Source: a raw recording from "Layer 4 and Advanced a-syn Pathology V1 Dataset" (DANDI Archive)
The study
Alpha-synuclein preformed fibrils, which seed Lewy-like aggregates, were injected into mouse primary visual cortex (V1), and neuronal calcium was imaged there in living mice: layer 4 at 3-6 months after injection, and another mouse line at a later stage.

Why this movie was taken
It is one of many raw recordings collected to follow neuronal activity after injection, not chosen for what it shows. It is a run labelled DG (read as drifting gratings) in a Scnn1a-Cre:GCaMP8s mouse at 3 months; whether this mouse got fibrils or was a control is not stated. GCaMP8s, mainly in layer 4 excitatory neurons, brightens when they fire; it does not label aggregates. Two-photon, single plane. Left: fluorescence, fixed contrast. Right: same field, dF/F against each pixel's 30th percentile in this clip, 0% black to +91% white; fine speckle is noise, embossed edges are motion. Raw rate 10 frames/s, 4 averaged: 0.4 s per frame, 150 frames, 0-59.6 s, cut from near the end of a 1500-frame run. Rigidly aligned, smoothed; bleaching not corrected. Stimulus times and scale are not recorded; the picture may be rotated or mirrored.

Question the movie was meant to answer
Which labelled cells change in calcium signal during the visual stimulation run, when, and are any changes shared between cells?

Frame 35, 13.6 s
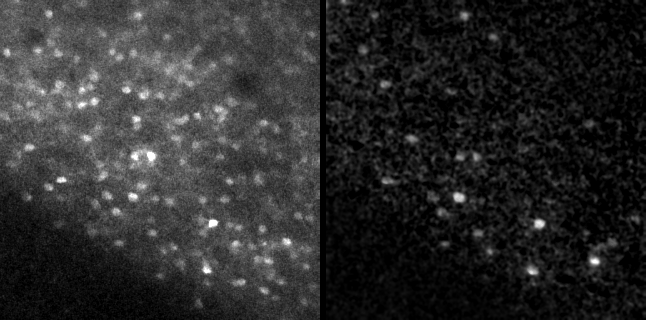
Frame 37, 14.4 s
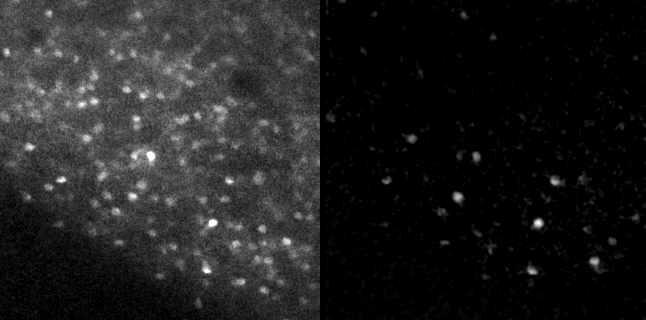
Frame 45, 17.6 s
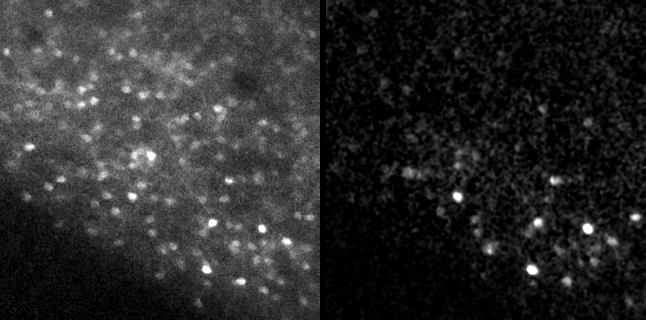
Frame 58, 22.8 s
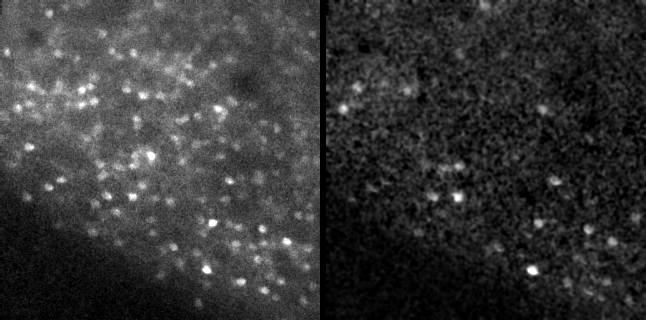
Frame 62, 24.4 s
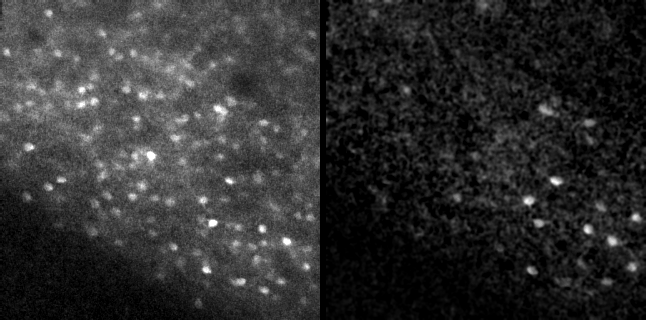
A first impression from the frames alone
Two separated neurons share a slow on-off envelope lasting more than 10 s, which the notes describe only in pieces. Seen in the sampled frames: both neurons are at least weakly raised in nearly every frame from about 14 to 27 s. Both are near baseline from about 28.8 to 35.6 s. Both are raised again from 36.8 s to about 51-53 s, and both are down by 54.4 s. Within each epoch their amplitudes differ: one peaks near 18 and 38.8 s, the other near 25-26 and 36.8-45.6 s. Established: GCaMP8s decays far faster than these epochs, so calcium must be renewed repeatedly. Inference: a slow shared gate (arousal, a repeated stimulus block, or a persistent subnetwork state) may set when these cells can fire, while fast input sets each burst. A simple focus drift fits poorly, because a neuron lying between them is near baseline through much of the second epoch and strong at 57.6 s, when both are off. Only two epochs are seen, and the pair was picked after the fact.

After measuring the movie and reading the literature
Two visual neurons share two active blocks
Two separated mouse visual cortex neurons were active together in two blocks of about 15 to 18 seconds, with bursts mostly on a 4-second beat that four of six recordings share, but the slow outline they share is no closer than the best chance pair among thousands.

What cannot be tested comes first: stimulus identity, running, pupil and injection status are absent, so the cause is inferred and nothing here bears on alpha-synuclein.

The first reader saw correctly. Two layer 4 neurons about a quarter of the field apart are quiet, active from about 13.5 to 28 s, quiet until about 36 s, active to about 53-55 s, then quiet. Their unsmoothed traces are the best match of 6,513 pairs (r = 0.87). Movement, focus and shared background do not produce this. One cell's flat plateau is partly the display ceiling. The neuron offered as evidence against drift does not lie between the pair. The clip is one plane with short averaging, which cannot make such blocks, but 60 s holds only two of them.

The proposed slow gate is less secure. The blocks contain repeated rises, mostly on a 4 s beat: 6 of 8 cycles in one cell and 7 of 8 in the other, against none at the opposite phase. The same beat appears in four of six runs, from three mice, at 2.8-3.0 s into each cycle counted from run start (p = 0.0004). It survives full background subtraction, locking 35 of 115 cells here; the other two runs are not significant. A rhythm internal to one animal would not align this way, so a visual programme is the likely source. In the other movies dim tissue also carries the beat, so some light leak there is not excluded; in this movie the dark corner does not.

Seen this way, the envelope is a list of trials on which both cells respond. Its slow likeness is not exceptional: time-shifting each cell gives a best pair as good or better in 32-44% of draws, and five pairs share two long epochs where four are expected. By the reader's own test the slow gate is not supported. Every other movie contains a distant pair at least as correlated.

Some evidence goes against a simple account. The fast match exceeds chance, and after the mean 4 s cycle is removed the pair still ranks 9 of 6,513 (r = 0.58). Shared tuning would give this, but so could another shared input. Why responsive trials cluster is also open: ordered directions, arousal gain or a network state would each do it. A strict repeat failed, and 41 cells matched across two runs agreed only marginally.

The nearest opened paper, PMC5955581, shows similarly tuned V1 cells correlating under gratings; PMC5030095 shows locomotion gain in layer 4. What remains is one untuned-by-measurement pair in one clip. No paper for this dataset was found. This is an ordinary case of a known kind.

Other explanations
1. Slow arousal or locomotion gain on visually responsive cells. For: established in V1 layer 4 (PMC5030095); the remaining population correlates 0.40 and 0.50 with the pair; on-trials cluster. Against a global gate: 15 of 113 cells anticorrelate with the pair, and A-B stays 0.92-0.93 after population removal. Untested directly. About 20%.
2. Ordered or blocked gratings producing the envelope (a version of the best explanation). For: weak population similarity bump near 24 s in main and other5. Against: absent in other6, no evoked recurrence, both cells off at 0-4 s. Between runs, 41 matched cells agree only 0.125 at the same run time (identity-shuffle 95th percentile 0.130), and two cells that follow the pair here score -0.55 and -0.39.
3. Persistent subnetwork state or direct coupling. For: residual fast correlation. Against: slow likeness at chance, two epochs only. About 8%.
4. Motion, focus, neuropil, bleaching. Rejected in a check, under 3%.
5. Screen light leaking into the detector as the 4 s rhythm. The dimmest 5% of pixels carry it in all 5 other movies (p <= 0.008), though those pixels are mostly tissue. In the main movie the dark corner does not (p = 0.69), and the rhythm survives full background subtraction in four runs. A leak would still mark the stimulus; it would not explain A-B.
6. Alpha-synuclein pathology: untestable, as injection status is unknown and aggregates are not labelled.

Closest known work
Nearest: PMC5955581 (opened, passages): mouse V1 layer 2/3 under gratings; similarly tuned neurons correlate strongly, orthogonally tuned ones negatively. Same: distributed correlated cells under gratings. Differs: layer 2/3, known stimuli, many repeats. Left as new: only one layer 4 pair with two long blocks in a single clip, tuning unmeasured.
PMC5030095 (opened, passages): locomotion raises V1 layer 2/3 and layer 4 excitatory responses during gratings. Differs: running measured, no pair envelope.
PMC8643497 (opened, passages): striatal fibrils increase pairwise correlation in somatosensory layer 2/3 during whisking, not when stationary. Differs: area, layer, stimulus, known controls.
PMC8376248 (opened, passages): stable coactive ensembles in V1 layer 2/3. Differs: ensembles over days, single grating direction.
PMC10060165 (not opened): jGCaMP8 indicators; its abstract supports fast kinetics.

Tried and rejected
- The first draft's claim of a rhythm in all six runs: narrowed to 4 of 6 runs and 3 mice.
- The first draft's implication that every cycle in a block has a rise: narrowed to 6 and 7 of 8.
- Z-drift, motion and background: rejected (a check had failed on a function argument).
- Strict 24 s repeat: cells should have been on at 0-4 s and were not.
- Fixed sequence between runs: borderline only.
- The first whole-trial null let pairs keep equal shifts and so contained the observed value; replaced in a check.
- The slow gate by its own refutation test: no stronger than the best shifted pair.
- Following A and B into other6 and other4: not possible.
- Projection and averaging: single plane, no projection. Four-frame averaging (0.4 s) cannot make 15 s epochs. The clips start at 7-23 raw frames into the 40-frame cycle, so clip processing cannot set the common phase. The 60 s excerpt limits the pair to two epochs, so recurrence is untested.

